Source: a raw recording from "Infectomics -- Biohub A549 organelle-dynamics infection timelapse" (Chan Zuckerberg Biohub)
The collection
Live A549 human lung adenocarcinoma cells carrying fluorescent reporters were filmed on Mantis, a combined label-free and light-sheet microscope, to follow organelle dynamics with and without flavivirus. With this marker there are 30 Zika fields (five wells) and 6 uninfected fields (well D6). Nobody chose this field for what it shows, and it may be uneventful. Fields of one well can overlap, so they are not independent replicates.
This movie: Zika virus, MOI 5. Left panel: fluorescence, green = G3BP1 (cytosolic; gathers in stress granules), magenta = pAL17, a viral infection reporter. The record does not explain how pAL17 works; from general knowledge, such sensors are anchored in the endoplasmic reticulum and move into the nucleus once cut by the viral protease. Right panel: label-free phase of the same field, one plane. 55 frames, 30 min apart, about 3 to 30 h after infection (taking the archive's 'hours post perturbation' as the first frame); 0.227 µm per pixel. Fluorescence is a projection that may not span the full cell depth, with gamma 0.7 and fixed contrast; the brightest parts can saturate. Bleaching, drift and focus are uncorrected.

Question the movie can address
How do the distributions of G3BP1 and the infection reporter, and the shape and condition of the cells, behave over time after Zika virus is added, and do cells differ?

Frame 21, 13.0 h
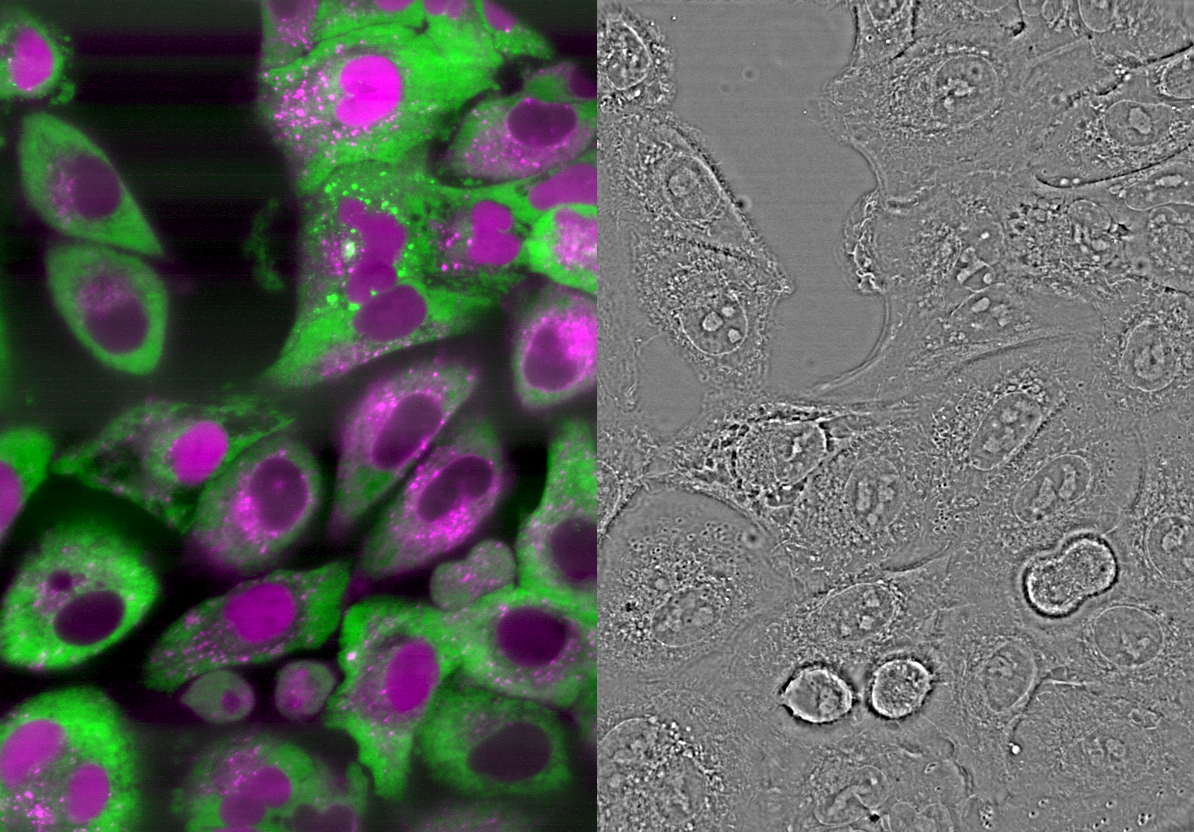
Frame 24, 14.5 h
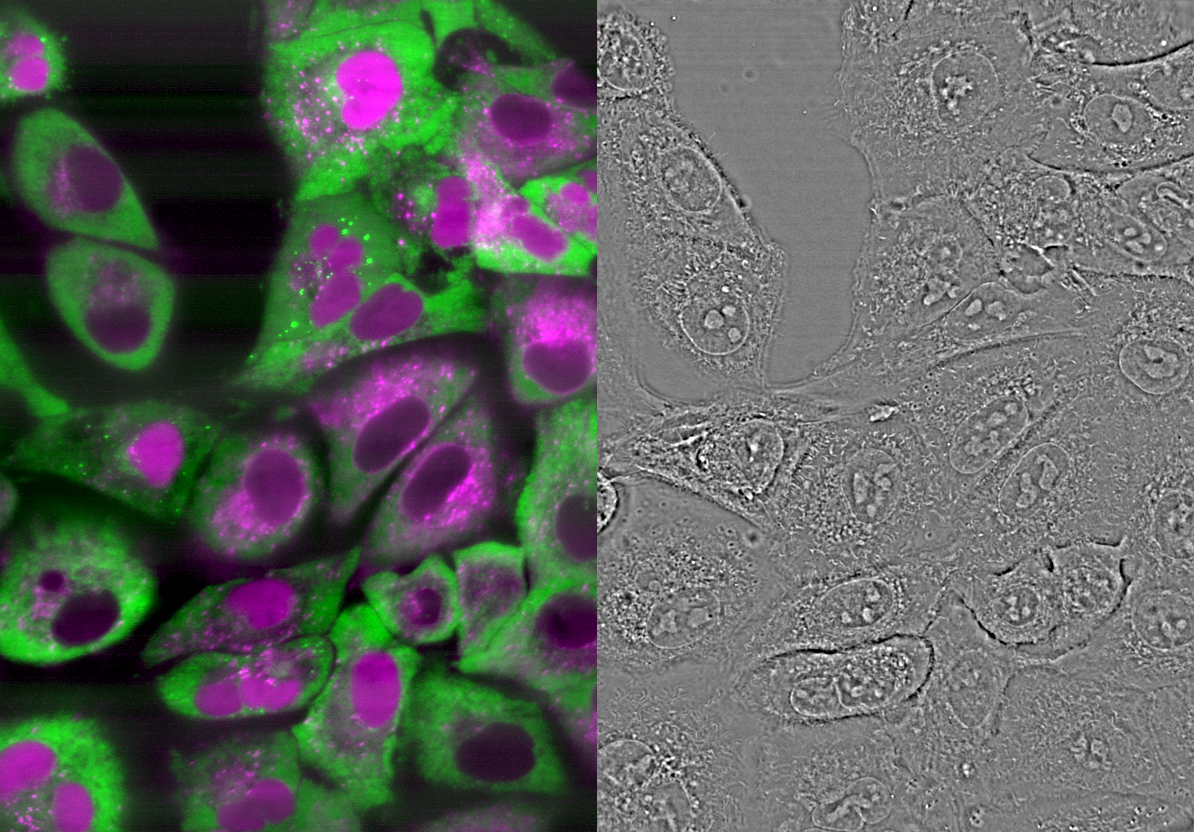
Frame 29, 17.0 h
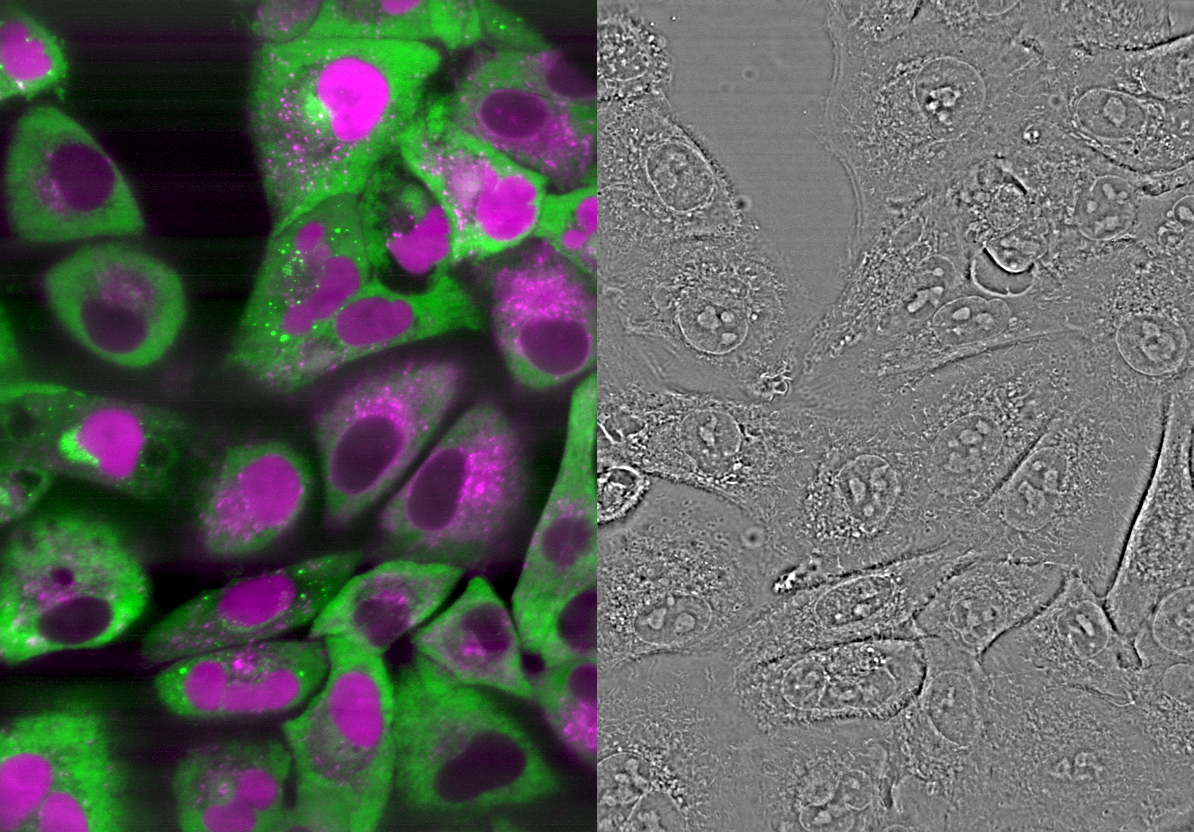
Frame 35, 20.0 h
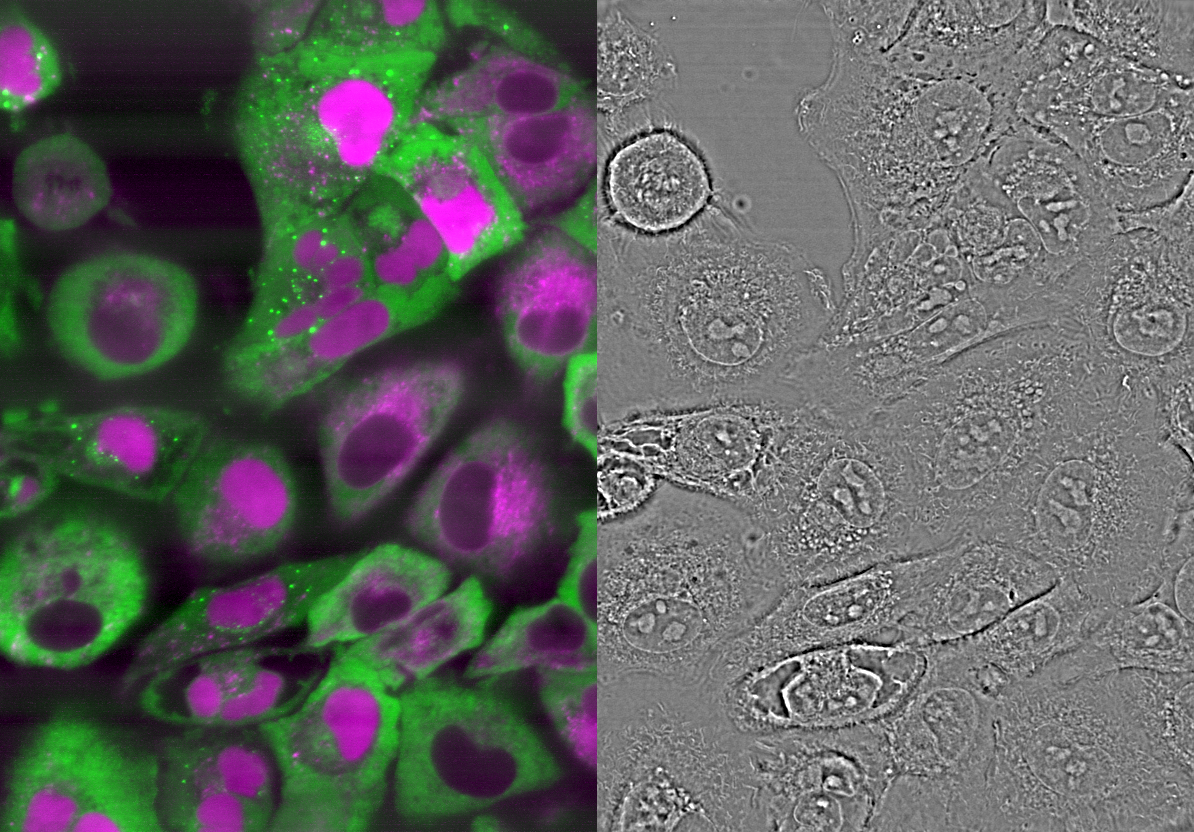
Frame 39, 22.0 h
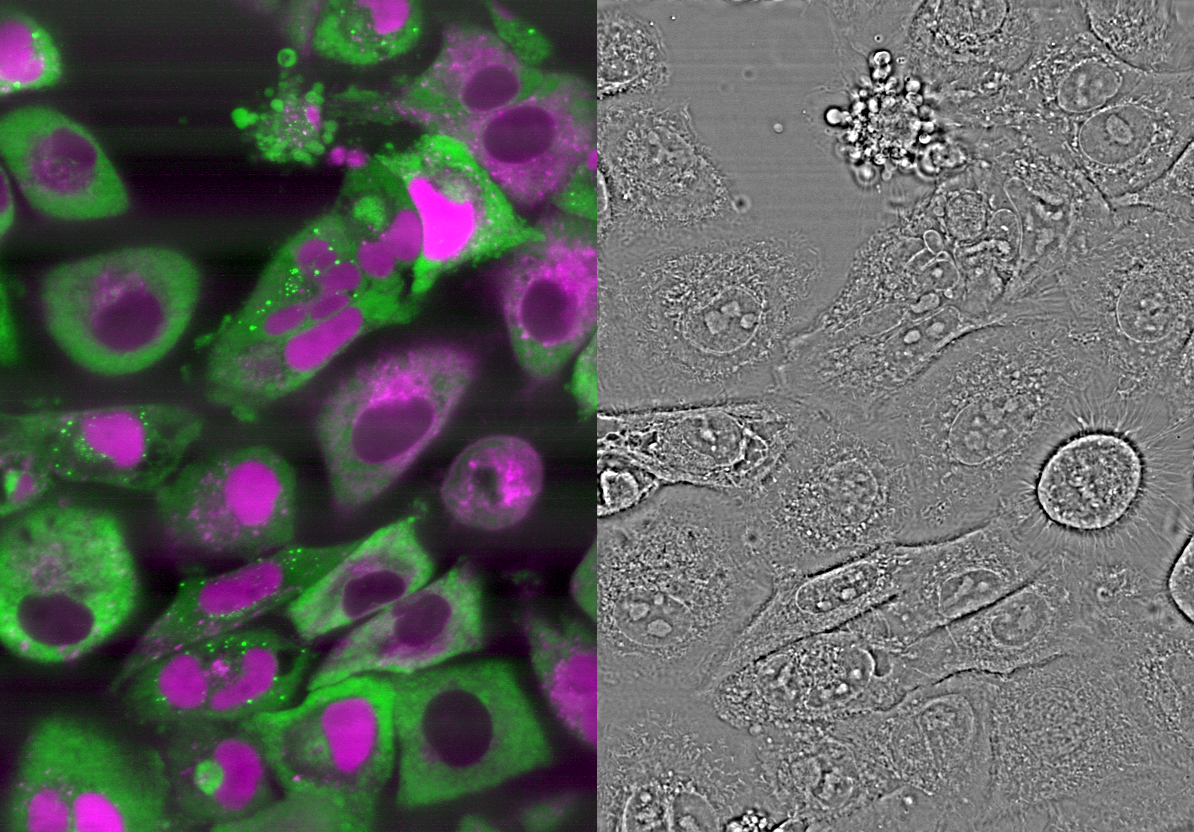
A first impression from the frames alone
Sisters share reporter relocation but differ in G3BP1 condensation for about 16 h. Seen: both sisters have similarly raised nuclear pAL17 by about 13-17 h. The lobed-nucleus sister carries G3BP1 granules from 12.5 h until it collapses, whereas the oval-nucleus sister stays essentially smooth and outlives it. The later reporter-positive division also gives one granule-bearing daughter and one that coarsens. Inference: granules need a second input besides reporter relocation. Here a missegregated or multilobed nucleus is a candidate, for example DNA damage, proteotoxic stress or innate sensing adding to the viral load.

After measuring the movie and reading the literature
Infected sister cells differ in stress-granule-like dots
In one tracked pair of daughter cells with signs of Zika infection, one carried bright G3BP1 dots for about 16 hours and the other none, but a count of 53 other reporter-positive nuclei gave no support for a misshapen nucleus being the reason.

What could not be tested: the trigger of the granules, since no sensor or stress-pathway marker was imaged, and whether sisters differ more or less than unrelated infected cells. The first reader's nuclear-integrity idea could be tested by correlation, and came out against.

The core contrast is real in one traced pair. A cell of the upper cluster divides near 4 h; one daughter acquires a lobed nucleus, the other ends with an oval one (sisterhood about 90%). Bright G3BP1 granules appear in the lobed daughter between 12.0 and 12.5 h (0 to 22) and 9-18 are present at the later sampled frames until it collapses at 29.5 h; the sister has none at 10 of 11 sampled frames and one spot on the shared border at the other. Similar cytoplasmic G3BP1 argues against an expression artefact. The projection may omit part of the depth, so faint or out-of-slab granules in the sister cannot be wholly excluded, but missing all of them for 16 h in an in-focus cell is unlikely. Gamma and saturation alter brightness, not presence; the late reporter ratio is vulnerable to nuclear thinning and to out-of-nucleus signal in the projection.

Three corrections. Reporter was unequal: the lobed sister led about 1.3-fold at onset, then fell behind. Survival barely differed, as the oval sister blebs in the last frame. The second supposed sister pair is one binucleate cell by 14.5 h.

That nuclear reporter does not suffice for granules is supported in this pair: the oval cell passes its sister's onset level and stays smooth for about ten hours. A probable C5 pair agrees by eye. Against independent sister fates, two B5 cells from an apparent division were both granular. For nuclear shape, 13 of 34 oval and 7 of 19 misshapen or paired reporter-positive nuclei had granules at 18.5 h in four Zika fields; scoring was unblinded and crude, so a small effect could hide, and the single highest count belonged to a binucleate cell. Lobed nuclei in the uninfected movie showed no evident granules, though that movie has 1-12 detected spots per frame at the 0.5 threshold.

The simplest account is known biology: about 10% of Zika-infected A549 cells have stress granules at 24 h, nearly all with phosphorylated eIF2alpha (PMC10830107). PKR or RNase L sensing as the hidden variable is inference; the small round dots could be RNase L bodies (PMC7008361). What is left as new is the lineage view, resting on one traced pair. No paper accompanies the record.

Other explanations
(1) Misshapen/missegregated nucleus as second input (first reader): 5-10%. Test that came out against it: >=4 granules in 13/34 oval and 7/19 misshapen or binucleate reporter-positive nuclei (38% vs 37%, Fisher p=1.0; one observer, not blinded, nearest-nucleus assignment, neighbours not independent; a modest effect is not excluded). Also: ordinary oval nuclei with granules in the main movie (nuclei 11 and 14); both C5 pair members misshapen, one granular; lobed nuclei in the control without evident granules by eye. For it: the traced pair itself, the binucleate granular cell, and a C5 binucleate cell with the highest count (34). Causal test (induced micronuclei) not possible here.
(2) Infection timing or load: contributor about 40%; the lobed sister led 1.3-fold at onset. Sole cause unlikely, since the oval one later exceeded that level for about 10 h without granules, though pAL17 may accumulate and so not mirror current load.
(3) Granules outside the projected depth, or low G3BP1: about 5-10%; both cells in focus, G3BP1 similar, but full depth cannot be checked.
(4) Not sisters: about 10%.
(5) RNase L bodies rather than stress granules: 40-50%; changes the name, not the difference.

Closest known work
Nearest opened: PMC10830107 (passages): A549 with Zika, 10% of infected cells contain stress granules at 24 h, nearly all of those p-eIF2alpha positive. Same virus and cell line; fixed cells, no lineage or reporter timing. PMC6613768 (opened, passages): Huh7, 1-25% of Zika-infected cells contain foci depending on marker; no live imaging. PMC7008361 (opened, passages): small round G3BP1-positive RNase L bodies in A549 given dsRNA; no virus lineage. Openings only, not read: PMC8177694 (cell-to-cell heterogeneity and timing of the RNase L mRNA-export block), PMC12839087 (cytosolic DNA and DNA damage induce stress granules; the first reader's route, without Zika), PMC5303270 and PMC5180086 (Zika and centrosome/mitotic abnormality). Left as new: only the lineage view, one traced sister pair holding opposite G3BP1 states for about 16 h; not found in the searches made.

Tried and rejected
A first spot count printed nothing. A 0.12 threshold counted texture and did not separate infected from control; 0.5 separates by roughly 3- to 10-fold at frame 32 and 0.8 almost completely. Automatic nuclear solidity was rejected because perinuclear reporter merged into the mask; nuclei were hand-classed. Pairs were followed in two other Zika movies only; neither birth was fully filmed or traced. Reporter intensity was not compared between granular and smooth cells across the 53.

